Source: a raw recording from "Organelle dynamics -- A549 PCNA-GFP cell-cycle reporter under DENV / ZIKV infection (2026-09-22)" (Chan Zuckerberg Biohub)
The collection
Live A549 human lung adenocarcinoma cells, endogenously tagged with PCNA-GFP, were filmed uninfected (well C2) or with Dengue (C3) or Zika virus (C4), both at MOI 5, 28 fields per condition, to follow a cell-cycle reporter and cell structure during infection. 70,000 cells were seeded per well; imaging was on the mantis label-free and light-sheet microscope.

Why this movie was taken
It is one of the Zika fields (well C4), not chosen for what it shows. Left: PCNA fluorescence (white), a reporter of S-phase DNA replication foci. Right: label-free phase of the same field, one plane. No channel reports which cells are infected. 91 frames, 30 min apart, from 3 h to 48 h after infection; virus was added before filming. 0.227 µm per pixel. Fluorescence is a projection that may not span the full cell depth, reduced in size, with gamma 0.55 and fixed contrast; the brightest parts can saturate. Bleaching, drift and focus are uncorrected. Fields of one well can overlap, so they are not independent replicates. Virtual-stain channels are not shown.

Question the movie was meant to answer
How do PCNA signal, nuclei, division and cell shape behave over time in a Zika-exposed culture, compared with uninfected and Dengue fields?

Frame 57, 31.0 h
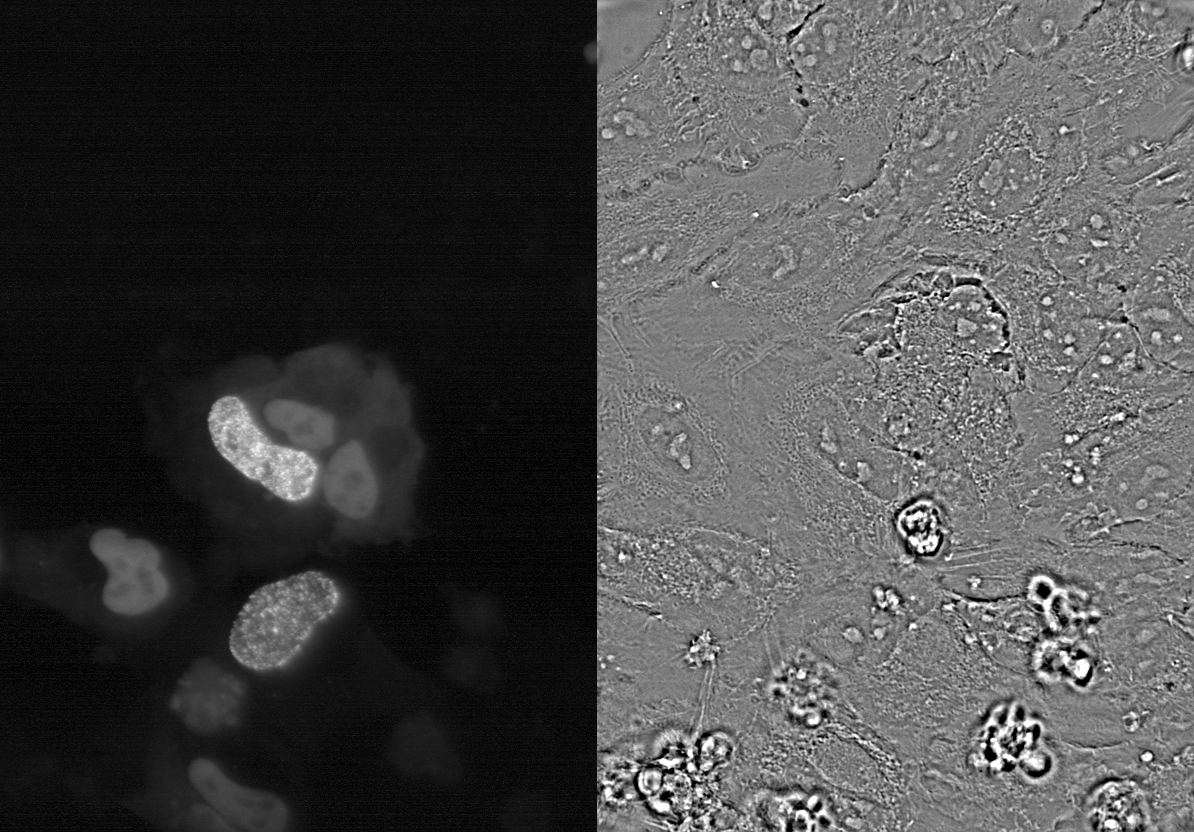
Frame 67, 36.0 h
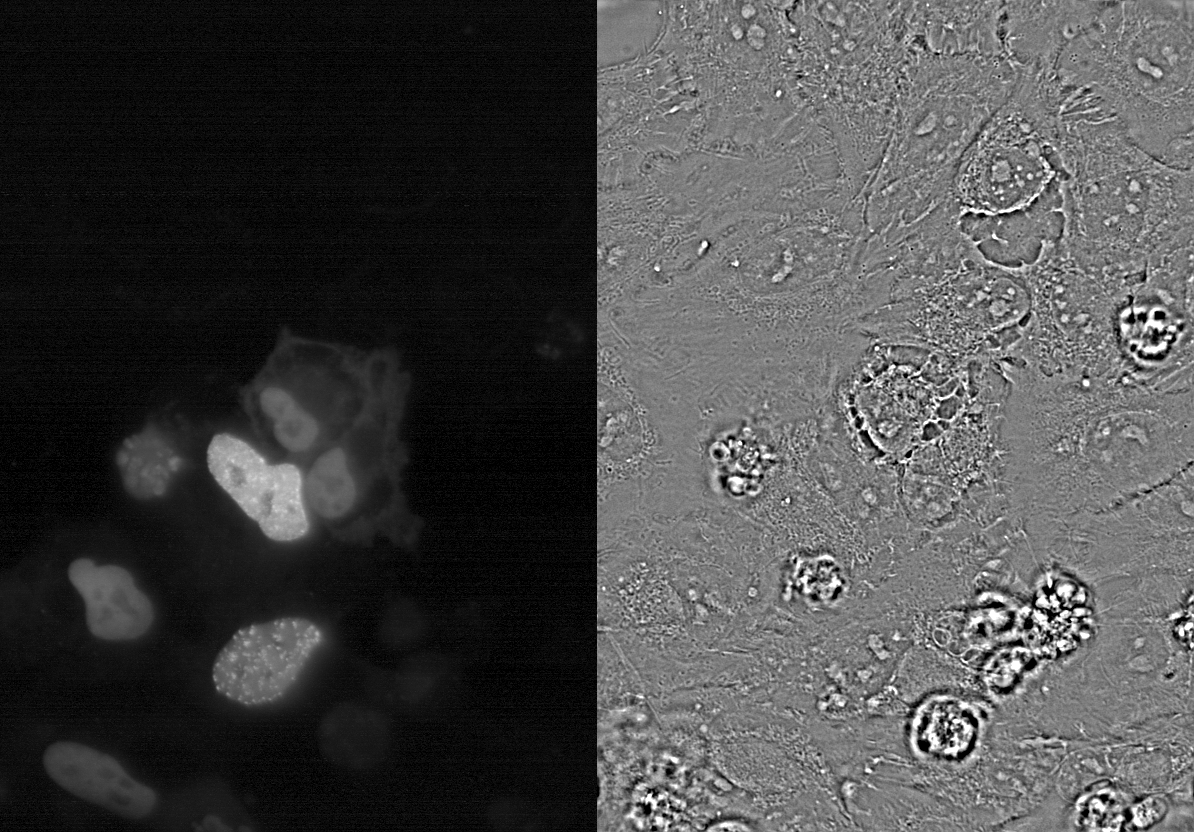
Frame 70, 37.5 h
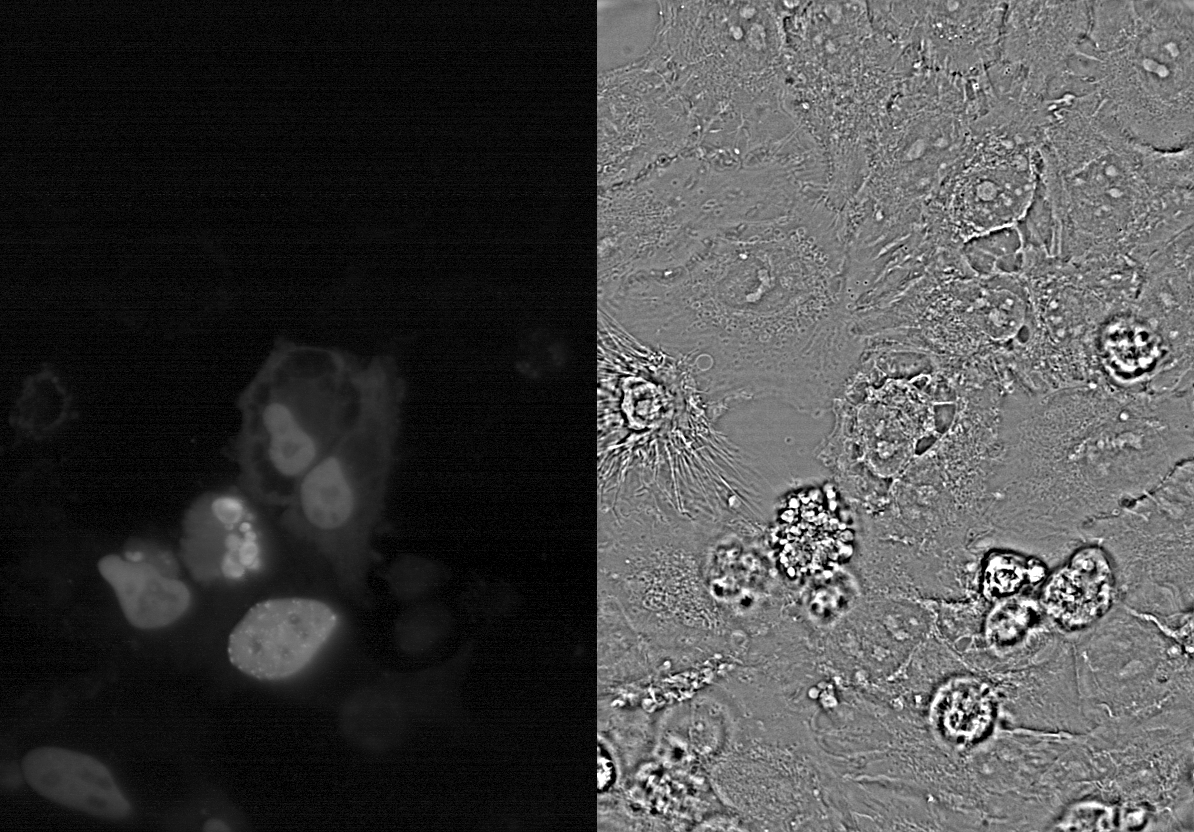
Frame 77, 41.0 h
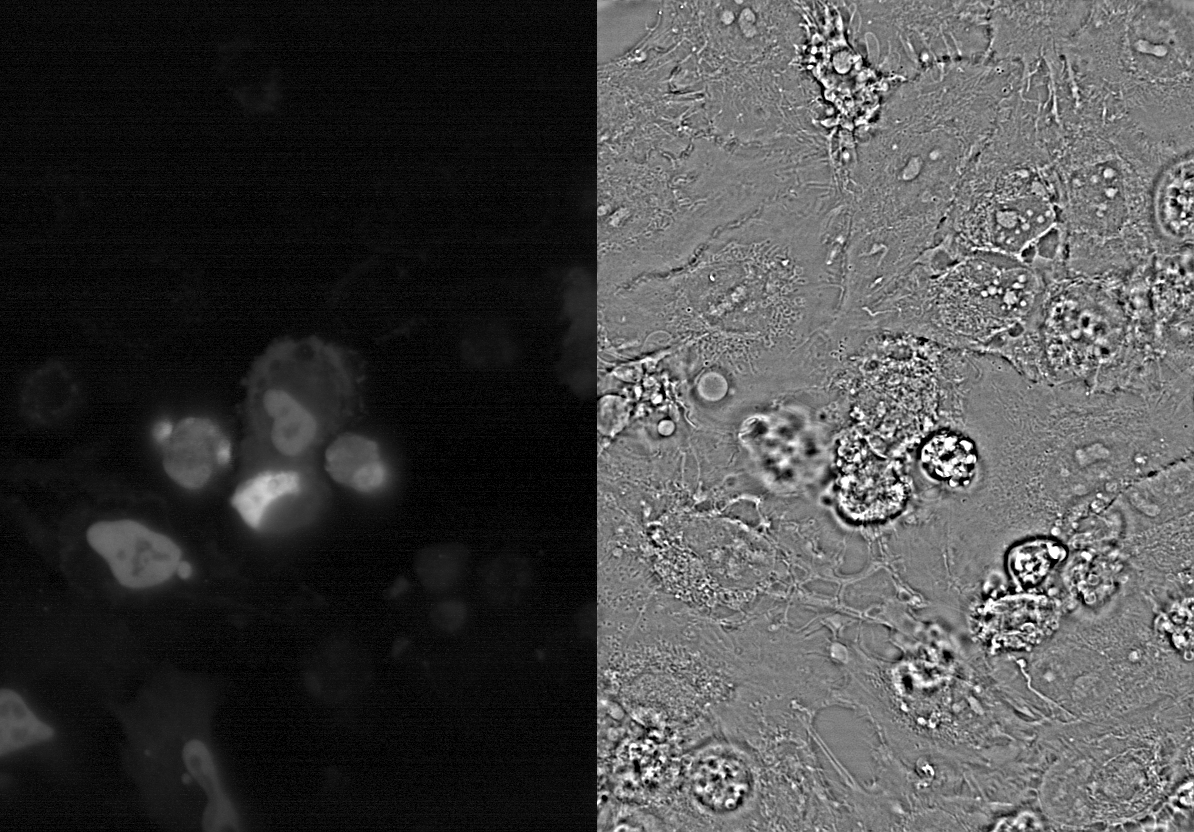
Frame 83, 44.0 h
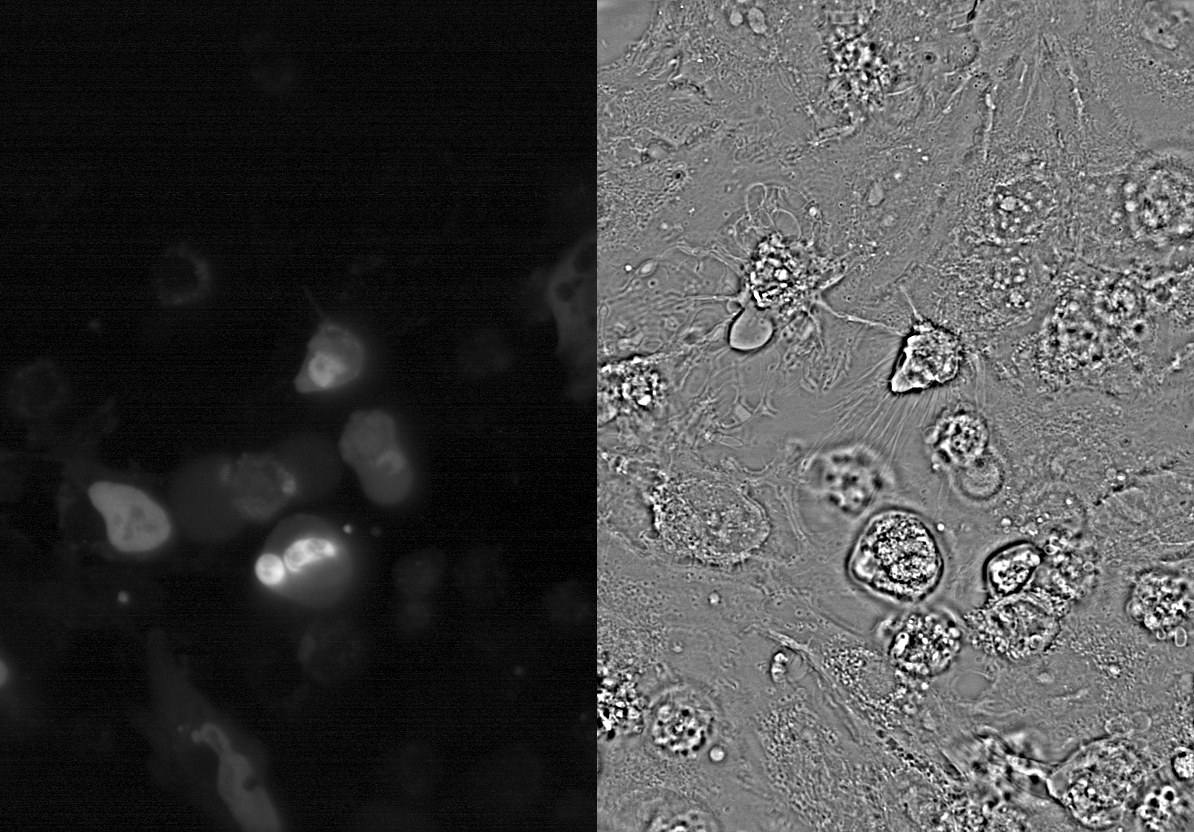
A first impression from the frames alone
Sparse PCNA points linger over a bright, even nucleoplasm at the end of S phase. Seen: the two early cells went from dense coarse foci on dark nucleoplasm to smooth nuclei within about 1 h. The later two instead keep isolated small points, many at the rim, over a high diffuse pool for about 1.5 and 3 h. Inference: bulk replication may be over while a few stalled, under-replicated or repairing sites keep clamps. The 26 h figure may then be about 22 h of S plus a residual tail. Both cells die soon afterwards, so unresolved DNA could link S exit to death, although failing cells could also be slow to unload PCNA.

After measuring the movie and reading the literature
DNA-copying clamps falter before Zika-exposed cells die
In two Zika-exposed fields, three cells that were still copying DNA lost most of their bright replication spots 1.5 to 5 hours before dying, without the clean finish seen in 18 of 18 uninfected exits, and in one of the three the spots briefly brightened again at largely the same places.

What is missing comes first: nothing here marks DNA synthesis, damage or infection, and Dengue was not examined, so cause and mechanism are untested.

PCNA clamps cluster where DNA is copied and spread through the nucleus when copying ends. The first reader saw two cells in a Zika field keep small PCNA points on a bright, even nucleus before dying, and suggested leftover clamps after bulk S phase.

The observation holds, with corrections. In 18 of 18 S-phase exits in three uninfected movies, coarse late clusters clear within 0.5-1 h; about one frame of sparse points is common, and none regains foci. Seven of seven earlier exits in Zika fields are equally clean. Cell B differs: foci collapse at 36 h, 21-32 weak points remain at 36.5-37.5 h, then foci return at 38 h (texture 5% to 15%, 54 points) and fade again by 40.5 h; it is dying at 41 h. The returning foci match positions of 2 h earlier (r=0.55; uninfected 0.15-0.35; chance about 0.2), although B's sites are also long-lived at other times (0.38-0.39) and never vanished entirely.

Could the projection make this? Three neighbours stay equally sharp and nothing saturates. But the same neighbours dim by 23-34% while B's foci fade, so a light or depth change is possible; they are still dim when the foci return, which argues against it as the sole cause. Raw stacks are needed.

Cell A was not seen to reach the end of S. It kept a fine pattern from 22.5 h, showed no coarse late clusters, and dispersed at 34-36.5 h before apoptosis at 37 h. Z7 in a second Zika field dispersed over 1.5-3 h and died at 28 h.

The interpretation is only partly supported. B's dense S phase was about 22 h, against 14.5-17 h in three uninfected cells, followed by a residue. But completed S with leftovers does not fit A or Z7, and slow unloading does not explain B's rebound. I favour (55%, inference) interrupted replication in cells already heading for death, with one failed restart. Reversible PCNA loss at drug-stalled forks is known (PMC11765805), and mild hydroxyurea lengthens S and erases late patterns (PMC3447815). What is left as new is the drug-free occurrence before death in Zika-exposed cells.

The count is small: three cells in two fields, one with a rebound, chosen without a full census. Normal Zika-field exits were early and abnormal ones late; 11 uninfected exits after 25 h were clean, so time in culture alone is unlikely, but general ill health and a specific viral effect cannot be separated. The record and searches do not report it.

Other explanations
1) First reader: bulk S done, a few under-replicated or repairing sites keep clamps. About 20% for B, under 10% for A and Z7. For: B had late texture; weak spots persist f72-76. Against: rebound to 54 spots; A and Z7 show no late stage.
2) Slow clamp unloading in a dying cell after completed S, about 10%. For: death follows. Against: B's course is not monotonic.
3) Repair re-recruitment at f71, about 15% for B and not separable from restart without markers. For: B dies 3 h later and A dies beside it at f69. Against: match to earlier foci (r=0.55).
4) Focus, depth or projection effect, about 10% for B's dip and rebound. For: neighbours dim at f67-70 and the projection may miss part of the depth. Against: neighbour edges stay sharp, B's nucleoli and rim dots remain visible, and neighbours are still dim when foci return at f71. It does not explain A or Z7.
5) Light damage alone: unlikely, since uninfected wells imaged alike give 0 of 18; an interaction with infection is not excluded.

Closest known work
Nearest: PMC11765805 (opened by passages): hydroxyurea dissolves PCNA foci while RPA gathers in the same regions; washout lets PCNA return in the same cell. Same: reversible focal loss. Different: drug-imposed, minutes, cells recover, no virus. Left as new: only the occurrence without a drug in Zika-exposed cells shortly before death (1 cell with return, 3 with loss).
PMC3447815 (opened by passages): live PCNA; end of S scored at the last focus; low-dose hydroxyurea more than doubles S and removes mid and late patterns, cells still finish. Different: no return or death.
PMC9093132 (opened by passages): Zika, DNA damage and mitotic catastrophe in neural progenitors; no PCNA kinetics in the passages matched.
PMC9606669 (abstract only): Zika-induced double-strand breaks; DNA-PKcs.
PMC7619400 (abstract only): PCNA/RFC depletion without the checkpoint, unfinished S and death; candidate mechanism only.

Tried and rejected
Saturation: none at B's events. Defocus: neighbour edges flat, but neighbour brightness dips, so depth effects are reduced rather than excluded. Repeated or misplaced f71: rejected. Sparse dots abnormal in themselves: rejected, uninfected cells show them for about one frame. The first tracker merged B with debris at f73-76 and an early long track jumped from B to A; replaced for B. A check totals for A and for B after f72 are unreliable and unused. The r of the frac-sites column in a check was not informative and is not used. A check gave no output and was rerun in parts. Dengue not tested.

